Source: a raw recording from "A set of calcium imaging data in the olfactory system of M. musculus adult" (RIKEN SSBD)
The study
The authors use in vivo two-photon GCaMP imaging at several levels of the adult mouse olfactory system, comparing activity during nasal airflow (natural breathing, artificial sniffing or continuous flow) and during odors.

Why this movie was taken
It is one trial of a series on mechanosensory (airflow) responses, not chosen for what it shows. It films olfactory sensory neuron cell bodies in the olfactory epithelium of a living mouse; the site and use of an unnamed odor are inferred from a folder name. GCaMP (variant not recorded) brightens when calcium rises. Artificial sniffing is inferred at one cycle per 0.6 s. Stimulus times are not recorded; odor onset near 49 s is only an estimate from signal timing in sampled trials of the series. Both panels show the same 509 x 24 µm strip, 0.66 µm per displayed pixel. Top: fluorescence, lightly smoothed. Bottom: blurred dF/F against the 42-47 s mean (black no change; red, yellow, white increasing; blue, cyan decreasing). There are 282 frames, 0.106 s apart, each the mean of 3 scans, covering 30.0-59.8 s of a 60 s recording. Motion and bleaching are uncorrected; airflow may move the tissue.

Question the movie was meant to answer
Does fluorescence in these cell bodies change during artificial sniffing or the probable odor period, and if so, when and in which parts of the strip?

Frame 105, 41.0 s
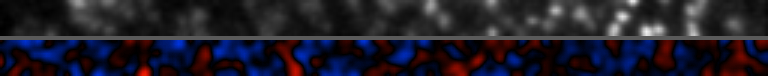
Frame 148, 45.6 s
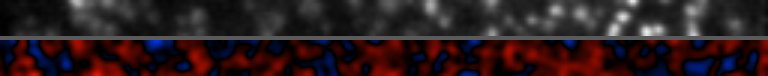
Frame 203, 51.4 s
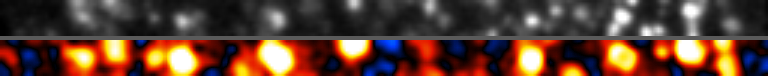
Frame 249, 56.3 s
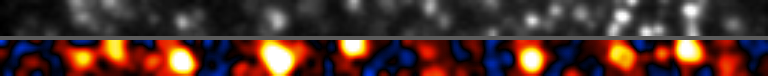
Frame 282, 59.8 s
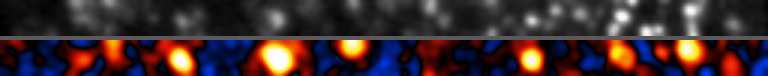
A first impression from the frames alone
Response latency is neither ordered along the epithelium nor simply predicted by response size. Seen: at 48.7 s only three neurons are clearly up, two in the sparsely labelled half and one near the opposite end. The somata near 234 and 352 µm show nothing clear at 48.7 s, yet both saturate dF/F by 49.5 s. The early cell near 457 µm is only moderately raised at 48.7 s. Inference: an odor front sweeping along the strip should not recruit cells at both ends before the middle. Late cells that then rise to the top of the display also do not fit a rule that the strongest are always earliest. Receptor sensitivity (threshold crossing), local mucus access or cilia length could set latency separately from final size. Alternatives are dF/F clipping, which hides true amplitude, and the low resting brightness of some cells, which inflates their ratio.

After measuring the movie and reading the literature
Smell neurons rise at different, repeatable times
In one strip of a living mouse's smelling tissue, 3 of 13 responding spots brightened about 0.1 to 0.4 s before the other 10 in each of four trials, but for only one of those 10 could a slow rise from the same start be excluded, and the speed of the rise did depend on place.

Limits first. The deciding tests, a dose series, blank trials, another field and receptor identity, could not be run. The strongest rival, a common start with slower rise, is excluded for only 1 of 10 late ROIs. The claim that timing is unordered along the tissue holds only for the very first rise.

What is seen is solid. In 4 of 4 trials of one strip, somata at 121, 184 and 455 µm brighten at 48.4-48.5 s. Those at 234 and 353 µm stay near baseline until 48.7-48.9 s, then become equally bright. Peaks overlap, 106-127 against 111-117, and the order repeats with rank correlations of 0.81-0.92.

Are late cells merely noticed late? Given the 184 µm cell's time course and their own noise, all 10 later ROIs should already have been brighter; each fell below expectation in 4 of 4 trials. If a cell may also rise more slowly or cooperatively, most of the delay can be absorbed: 4 of 10 remain unexplained at power 1.5 and 1 of 10, the 353 µm cell, at power 2. So kinetics differ for certain, while a separate start is shown for one cell.

Peak does not predict timing among 13 ROIs (rho -0.28 to +0.30), though a moderate relation would escape this sample. One odor front is unlikely to set first onset: cells 270 µm apart start within a frame while all 5 ROIs between them lag. Yet the 25% crossing follows position in 3 of 4 trials, and half-rise does so overall (-0.87). That trend is absent within the 6 sparse-end ROIs, inconclusive in the 6 strongest cells, and confounded with labelling brightness.

Data handling is not a likely source. Averaging three scans blurs time by 0.1 s for all cells alike, dF/F clipping was avoided by using the gray panel, spatial smoothing mixes only close neighbours, and motion is about 0.2 µm. The excerpt includes 18 s of baseline. Smoothing and 8-bit display do weaken the faint ROIs.

The cause is untested. Receptor-specific sensitivity acting on a building odor is the simplest account, with local delivery possibly adding to the later build-up. Mucus access and cilia length are not addressed.

Nearest known is PMC7335155, which reports highly diverse and trial-stable kinetics in OSN somata of mouse epithelium; PMC9354957 reports latency varying from cell to cell. What remains is a small comparison of timing with position and peak in one field. Spors 2006 and the source paper could not be read.

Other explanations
1. Same start, equal shape, merely crossing visibility later. Excluded for 10 of 10 later ROIs; about 3%.
2. Same start, slower or cooperative rise (including GCaMP nonlinearity). Not excluded for 9 of 10 later ROIs; excluded for 353 µm, narrowly, at power 2. About 40% as the main reason for most late cells. It fits 234 µm nearly as well as any model (power 1.9, no delay). Resting brightness does not predict fitted onset (rho 0.05) or half-rise (0.24).
3. One odor front along the strip as the cause of first onset. Unlikely (5%): cells at 184 and 455 µm start within a frame, while 5 of 5 ROIs between them are lower in 4 of 4 trials.
4. Position-dependent build-up (delivery, mucus, depth). Plausible (30%): half-rise rho -0.87, partial -0.77 given labelling brightness; but position and brightness correlate (0.68), there is no trend within the sparse-end 6, and the 6 strongest cells give -0.71 (half-rise) and -0.14 (25%).
5. Motion: mean shift 0.2-0.3 px, about 0.2 µm; too small for strong cells. The 285 µm ROI oscillates before odor.
6. Response to airflow rather than odor: cannot be tested without stimulus times.

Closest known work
Nearest opened: PMC7335155 (passages). OSN somata in mouse epithelium: kinetics across a field highly diverse, each cell's waveform remarkably stable across trials when respiration is stabilised (its Supplementary Fig. 1, not seen). Same: tissue, diversity, stability. Left as new: only the test of timing against position and peak, in one field.
PMC9354957 (opened by passages): 410 OSNs in one field, latency and waveform vary from cell to cell, read as multiple subtypes. Differs: no position test in the passages read.
PMC6597857 (opened by passages): OSN terminals under artificial inhalation; latency, rise and duration vary. Differs: glomeruli, single inhalations.
PMC6397951 (opened by passages): juxtaglomerular onset spans about 150 ms and depends on glomerulus. Differs: bulb interneurons.
PMC3240484 (abstract only): ORN bursts have glomerulus-specific latency, rise and amplitude.
PMC6674558 (Spors 2006): not available, so whether it already reports latency against amplitude is unchecked.

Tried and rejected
Against my reading or failed: power-2 same-start shape explains 9 of 10 later ROIs. No shift, power or combined transform of the 184 µm trace fits the other strong cells down to noise, so shapes truly differ and 'onset' depends on the threshold. At 25% crossing, position reaches p<0.05 in 3 of 4 trials. Half-rise is weaker in trial 29 (-0.59), and 75% crossing is not significant on the default peak window (-0.51, p 0.078). Exponential fits hit their 4 s limit in some stepped risers; 10% crossing fails for weak ROIs (false early times at 285 and 482 µm) and was not used for correlations in the argument. Ratio dF/F was ignored where local subtraction made the baseline negative. Background rule and ROI size did not change the half-rise result (-0.86 to -0.90). No repeated frames.

